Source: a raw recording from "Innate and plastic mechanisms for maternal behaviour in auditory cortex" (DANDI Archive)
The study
Isolated mouse pups emit ultrasonic distress calls, and virgin females can learn to retrieve them while co-housed with a mother and litter. The authors imaged calcium in excitatory or inhibitory neurons of female auditory cortex during tones, recorded pup calls, and calls morphed faster or slower, to ask how much call sensitivity is innate and how experience and oxytocin shape it.

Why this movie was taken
It is one of many recordings, from a series imaging mouse NV25 (listed as C57BL/6) before and during co-housing. This is the pup-naive baseline. It shows inhibitory neurons in vivo by two-photon imaging; a cell brightens as calcium rises with firing. The indicator is not named. Prototypical calls (the most common interval between syllables) were played; the session name lists 51f, j4a and js1. Sound times are not stored, so brightening cannot be matched to a call. One grey panel, 232 frames about 0.26 s apart, 0-59.14 s on the clip's clock, cut from raw frames 750-983 of 1220. A 3-frame running mean (0.8 s) and slight smoothing blur fast changes. Contrast is fixed, gamma 0.7. Motion and bleaching are uncorrected, so shifts or focus changes can mimic signals. Scale not recorded; the picture may be rotated or mirrored. The excerpt was not chosen for its content and may be uneventful.

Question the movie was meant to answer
Do inhibitory neurons in a pup-naive female's auditory cortex change their calcium signal while prototypical pup calls are played, and if so, which cells and how?

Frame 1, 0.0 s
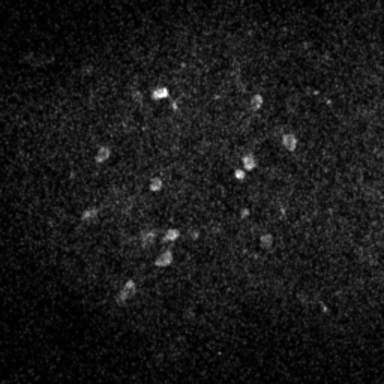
These are GABA-releasing interneurons in the auditory cortex of a female that has not yet lived with pups. Inhibitory cells are a minority of cortical neurons, which fits the dozen or so labelled somata scattered through mostly dim neuropil; the unlabelled excitatory neurons between them are invisible here. In other work, sound reaches such cells through thalamic and local excitatory input, and their GABA release sharpens the timing and selectivity of neighbouring pyramidal cells. Spikes open voltage-gated calcium channels, so the indicator reports firing indirectly, rising quickly and decaying more slowly. The experiment asks whether prototypical pup calls already drive these cells before maternal experience.

At this moment several somata form rings around a darker centre, as expected when the indicator stays in the cytoplasm and out of the nucleus, a sign of healthy expression. The brightest cell has a thin process with a swelling beside it, probably its own dendrite. Near the middle, a compact, evenly filled soma touches or nearly touches a larger one; it may be cut off-centre or have indicator in its nucleus. One frame cannot separate ongoing firing from high expression or better focus, so these intensities serve only as each cell's starting point.

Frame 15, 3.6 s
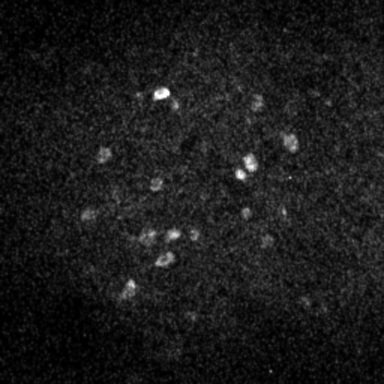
One small interneuron may already be loading calcium in these first seconds, while the tissue probably also shifts slightly in depth. The small cell beside the lower cluster is barely visible until about 2.8 s, then rises more than threefold by 3.6 s and gains a ringed outline. A burst of spikes could do this, but so could the cell entering the focal plane. The neuropil, the mesh of unresolved processes between the somata, brightens by nearly a fifth over the same second, which hints at wider input.

Depth is changing too: the cell below the cluster shows a clearer dark nucleus, a ringed soma near the top grows fainter and less defined, and a fine process near the lower edge fades. Gains in some cells and losses in others fit pulsation, breathing or movement of the animal.

The larger cell of the touching pair is another candidate. It brightens by 3.1 s and stays brighter at 3.6 s, while its compact partner gains less. A modest rise in firing could do this, but the soma also looks larger, so a deeper cut through it remains possible.

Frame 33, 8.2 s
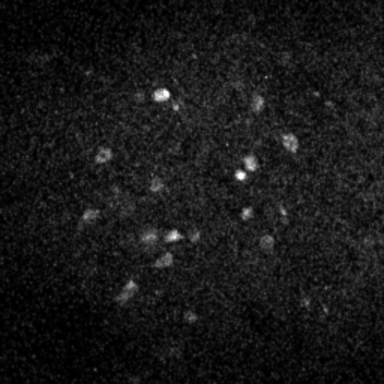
Several interneurons now raise their calcium together, the first sign of a shared event. The compact cell of the touching pair climbs from about 3.6 s, the middle cell of the lower cluster more than doubles between 4.4 and 5.4 s, and the cluster's small neighbour and the small soma below the pair also about double, all peaking within half a second of 5.5 s. Common excitatory input, perhaps a call, or an arousal or movement signal would recruit them together.

The falls differ from cell to cell. The middle cell and the small neighbour lose about half their peak signal by 7.4 s, whereas the compact cell stays high until about 7.2 s and eases by 8.2 s. Quick rises with slower decays fit bursts of spikes loading calcium that is then pumped out, with longer firing or stronger buffering in the compact cell.

Focus shift remains a partial rival. The larger touching partner and the cell below the cluster are also brightest before about 6 s, and by 8.2 s the latter loses its dark nucleus while the outer soma gains a clearer ring. The surrounding neuropil rises only slightly, so the event is clearest in a few somata.

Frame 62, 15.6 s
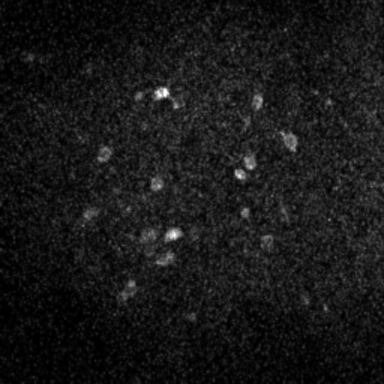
The compact interneuron of the touching pair is coming down from its calcium rise: it dims in steps from 8.2 s to about 14 s, while its larger partner stays nearly steady, then recovers slightly by 15.6 s. Drift would probably have affected both cells, so this favours calcium clearance, though a cell this small leaves the focal plane easily. A fall lasting several seconds is long for one brief burst; firing probably tapered off, or calcium buffers slowed clearance. The small soma below the pair fades in parallel by about 12 s but also looks smaller, so it is weaker evidence.

The middle cell of the lower cluster behaves differently. It dims by 10.8 s, brightens briefly at 11.8 s and again more strongly at 14.3 s, roughly doubling within a second, then gives up about a quarter of its peak signal by 15.6 s. Separate bursts followed by clearance are plausible, without the pair's cells joining in. Some firing in these interneurons is therefore private to one cell and not driven by a shared input.

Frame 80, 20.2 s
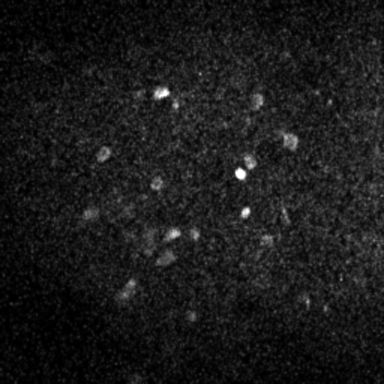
The compact interneuron of the touching pair enters a second calcium rise, as strong as its first. It brightens by 16.4 s, climbs until about 18 s and stays high to 20.2 s, while its touching partner stays steady or dims slightly. A climb over two seconds with no decay suggests repeated spiking, with calcium entering faster than pumps clear it, though near-white display may hide changes at the peak.

Two other small cells join it. The small soma below the pair and the lower cluster's small neighbour each about double between 15.6 and 16.9 s, in step with the compact cell's onset, and the small soma rises further at 18.4-18.7 s and again by 20.2 s without enlarging. Shared excitatory input or a slow arousal signal could start all three, with each cell then following its own firing.

The middle cell of the lower cluster instead keeps declining, so the rise is limited to a subset. The swelling beside the brightest cell stays a small spot, and the fine process beside the small soma appears by 20.2 s, so some focal shift accompanies these gains.

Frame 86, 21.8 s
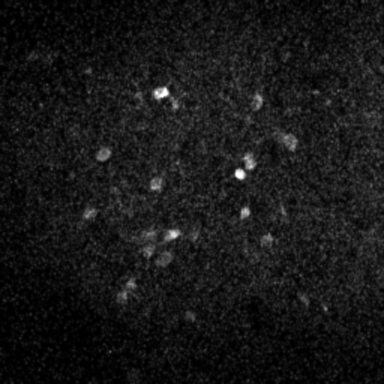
The compact interneuron of the touching pair keeps its calcium fairly high but begins to lose it: its signal falls by about a fifth, mostly after 21 s, so firing has probably begun to taper while clearance is still slow.

The small soma below the pair peaks at about 20.5 s and then loses signal steadily, leaving a dimmer, uneven profile by 21.8 s. The lower cluster's small neighbour falls over the same second. Parallel calcium clearance after a shared input ends would fit, with faster clearance or an earlier end to firing in these two than in the compact cell.

The tissue is changing depth at the same time. The brightest cell regains a dark nucleus, the elongated pair of somata near the lower edge separates into two bodies, the larger touching partner becomes two-lobed, and somata on the other side of the cluster sharpen. Focus may therefore contribute to all three falls. No new transient spreads across the population in this interval.

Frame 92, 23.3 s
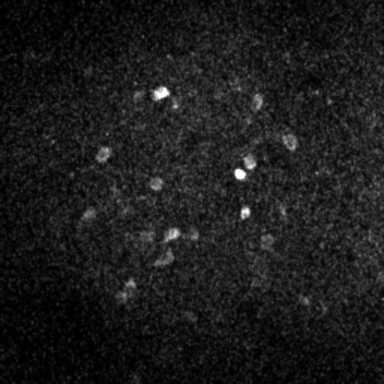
A shared rise begins at the end of this interval. From 22.8 to 23.3 s the neuropil, made largely of the unresolved dendrites and axons of labelled cells, brightens by roughly a quarter across the field. The small soma below the touching pair climbs by about three quarters in the same half second, the compact cell by about a third, and the lower cluster's small neighbour by more than half. A wave of input that excites the processes of many interneurons and drives a few to spike would give this pattern.

Before that, the small soma sits at a dim level and the compact cell eases slightly until about 22.5 s, as calcium clears from their previous rise.

Depth changes as well: the swelling beside the brightest cell shrinks to a spot, that cell's dark nucleus fills in, the larger touching partner turns from two-lobed to a single ring-like body, and the outer soma gains a clear ring. Refocusing could add to the gains of small somata, but it does not easily brighten neuropil everywhere at once. The middle cell of the lower cluster becomes rounder with little brightening so far.

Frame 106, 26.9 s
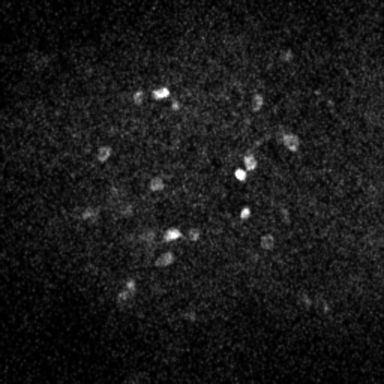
The interneurons go through the strongest shared calcium event so far, in two waves. The neuropil crests near 24 s, about two fifths above its level before the event, falls almost back by 25 s and crests again near 26 s. The small soma below the touching pair and the lower cluster's small neighbour follow both waves, with peaks near 24.3 and 25.9 s. The middle cell of the cluster rises by about two thirds to a peak near 24.3 s and then holds a plateau, and the compact cell stays near the display limit, where further rises would be hidden.

The somata crest slightly after the first neuropil wave. In striatal interneurons, neuropil calcium likewise precedes somatic calcium and reports collective activity [PMC6338468]. Shared input is the likely cause here, from sound, arousal or movement; nothing in the movie separates these.

Other somata, such as the ringed cell beyond the outer soma's process, hardly change, so recruitment is selective. Depth also shifts: a thin process, probably a dendrite, arches from the outer soma toward the pair at 23.8 s and then appears in fragments, and a dim cell beside the brightest one sharpens.

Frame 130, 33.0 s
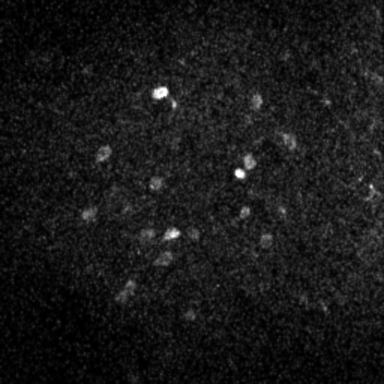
The small interneuron below the touching pair, the compact cell and the lower cluster's small neighbour are probably all clearing calcium as their firing tapers off. The small soma dims, recovers partly at about 28.2 s, holds until 29.4 s and then drops to a low level by 31 s. The neighbour has a matching second rise near 28.7 s and fades by 31.5 s. The compact cell also recovers to near its maximum at 28.2 s, then loses about two fifths of its signal by 31.5 s, a fall partly hidden because the cell stays close to the display limit. Each later crest of the two smaller cells is lower than the last, as expected of a fading shared drive.

The small soma is already dim at 31.0 s, before the brightest cell regains its dark nucleus at 32-33 s, so depth does not set its brightness alone, though its profile also shrinks.

The middle cell of the cluster ends its plateau by about 31.5 s and brightens again at 33.0 s, together with a slight recovery of the compact cell. That could be renewed spiking, but fine branched processes come into view at the far edge at the same moment, showing a fresh focal shift. The swelling beside the brightest cell narrows into a thin stalk, as a dendrite would.

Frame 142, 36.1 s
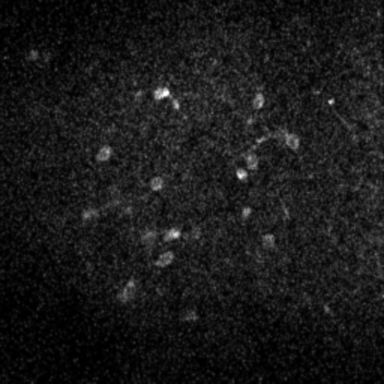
The tissue is changing depth, and this probably explains most of the interval. The outer soma beyond the touching pair shows its dendrite growing clearer from 33.5 s and tracing a continuous arc past the pair by 34.1-35.1 s, before its far end fades by 36.1 s. A dendrite cannot grow that far in a second; a process already there has entered the focal plane. The branched processes at the far edge fade over the same seconds, while a thin fibre trailing from a bright spot appears elsewhere.

The compact interneuron falls from the display's top by about 34 s and stays lower, with an uneven profile by 36.1 s. Its firing may have tapered off, letting calcium clear, but its partner and the brightest cell also dim, so focus is a strong rival.

The brightest cell's swelling now joins the soma by a neck and continues faintly outward, strengthening the dendrite reading. The middle cluster cell shows no new rise, and no shared transient appears.

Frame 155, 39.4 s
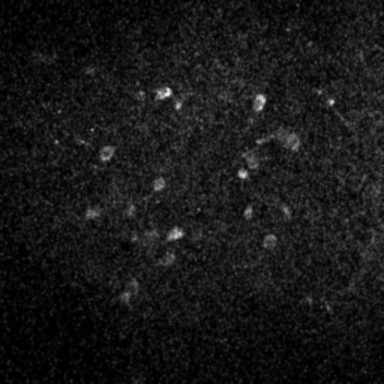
The tissue is still moving in depth, and this probably explains the largest change here: the brightest interneuron continues to dim and by 38 s is at about half its level of 33 s. The larger touching partner also loses signal and spreads into a pale, broad ring, the cell below the lower cluster fades by 37.1 s and stays faint, and the outer soma blurs toward its dendrite. The brightest cell's swelling loses its neck, as expected of a dendrite slipping partly out of focus. A fall in firing of the brightest cell cannot be excluded, but losses in so many neighbours together point to a poorer slice through them.

The ringed interneuron on the far side of the arching dendrite does the opposite. It brightens gradually from about 36.5 s to roughly half again its earlier level by 39.4 s, keeping its dark nucleus. Sustained spiking loading calcium into the cytoplasm would fit, but a better-centred slice could give the same result.

The compact cell shows no sustained rise. The middle cluster cell dips around 37-38 s and partly recovers, and the small soma below the pair peaks weakly near 38.5 s. No shared transient appears.

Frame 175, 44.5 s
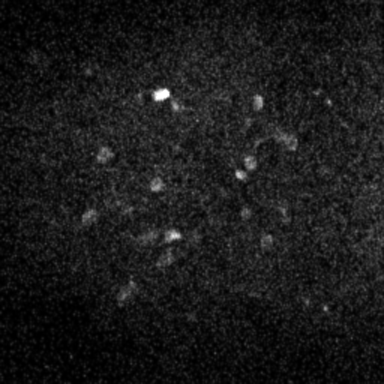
The brightest interneuron recovers the signal it had lost, and returning focus is at least as likely as new firing. It changes little until about 41.2 s, brightens by 42.0 s and reaches a near-uniform display-limit signal by 44.5 s, but that is close to its level at 33 s, before the tissue moved. Its dark nucleus disappears, as expected of a slice through nucleus-free cytoplasm, and its presumed dendrite dims and spreads rather than brightening with the soma. A calcium rise may be superimposed, but it is not needed.

The ringed interneuron beyond the arching dendrite dims from about 40 s and loses its clear ring, so its earlier gain may also have been focus. The larger touching partner tightens into a small ring, again suggesting a depth change.

Brief firing is more credible in two other cells. The compact cell gains more than half again its signal, peaking at 42.0 s, and is back down by 43 s; the middle cluster cell peaks later, near 42.8 s, and also falls. Their brevity and different timing fit short, separate bursts, while the small soma below the pair stays dim.

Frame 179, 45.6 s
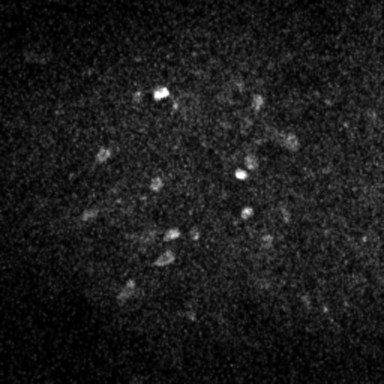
A second clearly shared event reaches the interneurons. The neuropil brightens by about a third across the field, starting at about 44.5 s and cresting at 45.1 s. The compact cell of the touching pair doubles its signal between 44.5 and 45.6 s, the small soma below it nearly triples, starting a little later, and the cluster's small neighbour and the cell below the cluster about double. Input that excites many labelled processes and makes a few somata spike would give a field-wide rise with a selective somatic response. Sound, arousal or movement could each supply it.

Recruitment is not universal: the middle cluster cell and the larger touching partner stay near their earlier levels, so this is not simply brighter illumination of everything.

Some refocusing accompanies the event. The cell below the cluster regains a tapered outline, the brightest cell's swelling shrinks and the arching dendrite fades, so the gains of the small somata may be partly focal. The depth changes at 33-39 s, however, shifted many outlines without any comparable rise in the central neuropil. The brightest interneuron stays display-limited.

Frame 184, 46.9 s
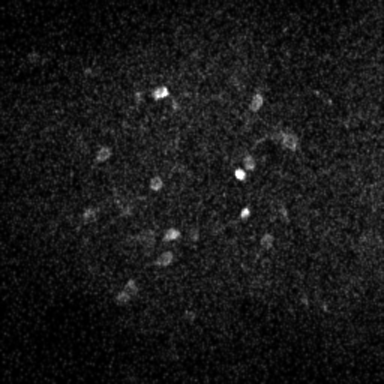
The shared drive is ending while calcium in the two small interneurons crests and starts to clear. The neuropil falls back to its resting level by 46.9 s. The small soma below the touching pair keeps rising to about 46.1 s, near the display limit, then loses roughly a third of its signal by 46.9 s as its profile narrows. The compact cell crests slightly later, near 46.3 s, and has lost about a tenth. Somata that crest about a second after the neuropil fit spikes accumulating calcium in the cell body, where clearance is slower than in thin processes; longer firing in the compact cell, or stronger buffering, would explain its delay.

The cluster's small neighbour and the cell below the cluster also fall. Depth is changing at the same time: the arching dendrite returns, the elongated pair near the lower edge separates and the brightest cell begins to regain a darker centre. Focus may therefore speed these losses, but it does not explain the earlier field-wide rise.

The larger partner and the middle cluster cell show no clear change, so the response remains cell-specific.

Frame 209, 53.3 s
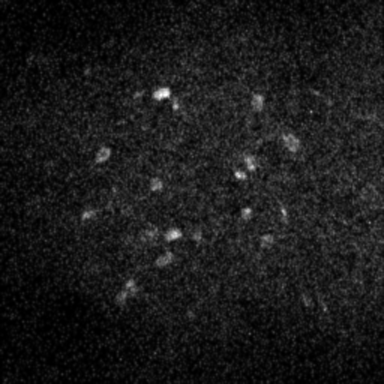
The two small interneurons, the compact cell of the touching pair and the soma below it, are probably clearing calcium after their overlapping rises, each at its own pace. The small soma loses much of its signal by 47.9 s and is dim by 48.9 s, as if its spiking stopped soon after the peak. The compact cell falls more gradually, with a small rebound near 50.5 s, until about 51 s, so its firing may have tapered off, or its calcium may be buffered more strongly. Through 48.9 s its touching partner and the middle cluster cell change little and the neuropil stays at rest, which favours calcium over focus, although the arching dendrite fades over the same seconds.

Later changes are less secure. The outer soma blurs at 50.2 s, and by 53.3 s a thin process appears beside the small soma while the larger partner becomes two-lobed, so focus has shifted. In the last quarter second the neuropil also brightens by about a fifth, and the small soma recovers with it, which may mark the start of another shared input. The brightest interneuron stays high, which could mean continued firing or simply strong expression.

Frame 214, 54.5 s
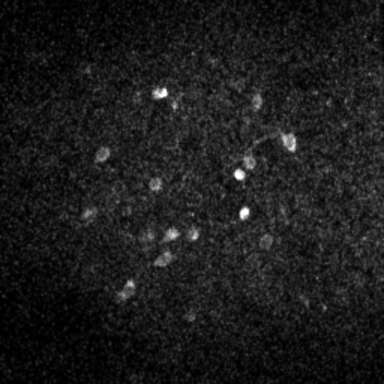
A third clear shared event engages the interneurons. The neuropil holds about a third above its level at 53.0 s, and several somata climb together: the small soma below the touching pair rises more than two and a half times, its lower-cluster counterpart, the small neighbour, by a similar factor, and the compact cell and the outer soma about double. Common excitatory drive, whether from sound, arousal or movement, would recruit this subset while the middle cluster cell stays nearly flat.

The order differs from the last event. The small soma leads, rising from 53.5 s and nearing the display limit by 54.0 s, and the compact cell follows mainly from 53.8 s; near 45 s the compact cell led. If spiking drives both, they do not answer a shared input in fixed order.

Depth changes as well. The outer soma sharpens into a bright ring while its arching dendrite reappears, the larger partner turns from two-lobed to a dim ring, and the process beside the small soma fades. The compact cell goes from a small, flattened profile to a full, round one, so part of its gain is probably refocusing.

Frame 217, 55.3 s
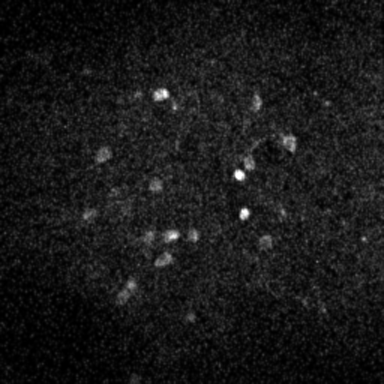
The shared event passes its peak while the two small interneurons still hold high calcium. The neuropil drops back to its resting level by 55.3 s. The compact cell of the touching pair and the small soma below it crest at about 54.8 s and have lost only about a tenth and a sixth by 55.3 s, as expected if spikes have loaded the cell bodies and pumps clear them slowly. The cluster's small neighbour crests with them and falls by about a quarter.

The outer soma dims steadily from 54.5 s, and its ring and the near part of its dendrite fade. Calcium leaving this cell would fit, but the elongated pair near the lower edge also separates into two bodies and the larger touching partner narrows, so the tissue is probably moving to another depth at the same time. That shift makes the persistence of the two small cells more notable, since drift would be expected to dim small somata quickly.

The middle cluster cell brightens only slightly by 55.0 s and loses its tapered outline, so new spiking there is uncertain.

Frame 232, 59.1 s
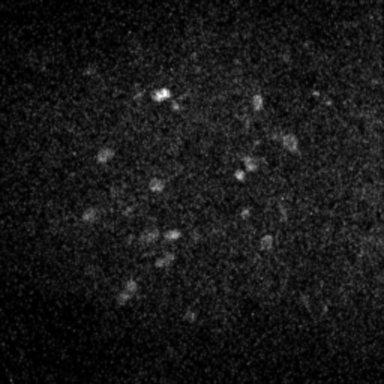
The compact interneuron of the touching pair and the small soma below it are probably clearing calcium as their firing subsides, again at different rates. The small soma falls first, clearly by 55.8 s and to a dim state by 57.3 s, and is faint and shrunken by 59.1 s. The compact cell stays bright until about 56.6 s, then drops by 57.3-57.9 s. The same order followed their rises near 46 s, which fits shorter spiking or faster clearance in the small soma. The neuropil stays at its resting level throughout, so no new shared input arrives.

Focus still contributes. The larger partner broadens into a clearer ring as the compact cell flattens, the arching dendrite fades, and the process beside the small soma returns, as it had by 53.3 s. A recurring tissue movement could therefore produce part of this repeated sequence.

The brightest interneuron stays high, while the middle cluster cell loses more than a third of its signal, mostly in a first decline by about 56.5 s and a second after 58 s. The excerpt ends with the somata near their low levels, and none of the activity can be attributed to a pup call.

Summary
GABA-releasing interneurons convert synaptic drive into spikes, which admit calcium and brighten the indicator; pumps and buffers then clear it. In other work, such cells shape the timing and selectivity of pyramidal cell responses to sound. Here activity came partly as shared events that recruited a subset of cells. Near 24-26, 45 and 53-55 s the neuropil between the somata brightened by about a third to two fifths across the field, and three small somata rose with it: the compact cell of the touching pair, the small soma below it and the lower cluster's small neighbour. The same three also rose near 5.5 s and from 16 s, with a weaker neuropil change. The middle cell of the lower cluster joined at 5.5 and 24 s but fired alone near 14 s and stayed nearly flat at 45 and 54 s. Several other somata hardly changed. Depth shifts recurred throughout, clearest at 33-39 s, when a dendrite entered focus and the brightest cell and the larger touching partner dimmed. Those shifts did not lift the central neuropil, so focus alone does not readily explain the shared events, though it probably exaggerates some changes in small somata.

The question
The movie answers this only partly. A subset of interneurons in this pup-naive female probably changed their calcium: the compact cell, the small soma below it, the cluster's small neighbour and, less regularly, the middle cluster cell. They rose over one to two seconds, often together and with the neuropil, and fell at different rates. Whether calls caused this cannot be answered, because sound times are missing and spontaneous activity, arousal or movement could also produce shared events. In other work, VIP interneurons in auditory cortex are activated during movement [PMC6751373]. One excerpt from one animal also says nothing about experience or oxytocin.

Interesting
1. Three small somata rose together: after slow drift is removed, their signals correlate at about 0.8. They could belong to one interneuron subtype sharing input or arousal drive. Confidence is moderate that they covary and low about why, since small cells also leave focus easily. Another recording of what appears to be the same field, made later, had neuropil rises without this joint response, so the coupling may depend on session or depth. Correlating all 1220 motion-corrected frames with sound, pupil and running, then staining for VIP, somatostatin and parvalbumin, would test this.

2. Near 45 s and 54 s the neuropil rose and fell before the somata, which crested up to about a second later. Neuropil leads somata in striatal interneurons too, where it reports collective spiking [PMC6338468]. Faster clearance in thin processes could also explain it. Confidence is moderate for the order and low for the cause; faster imaging with simultaneous electrical recording would separate them.

3. The small soma faded before the compact cell after 47 and 55 s. Shorter spiking, or weaker calcium buffering, could explain it. Confidence is low, because depth changed too. Matched evoked spike trains would separate firing from clearance.

4. The brightest interneuron fell to about half its signal by 38 s and recovered by 44.5 s, probably mostly through focus. Its high level may reflect tonic firing or simply strong expression. A calcium-insensitive second fluorophore would distinguish these and track depth.

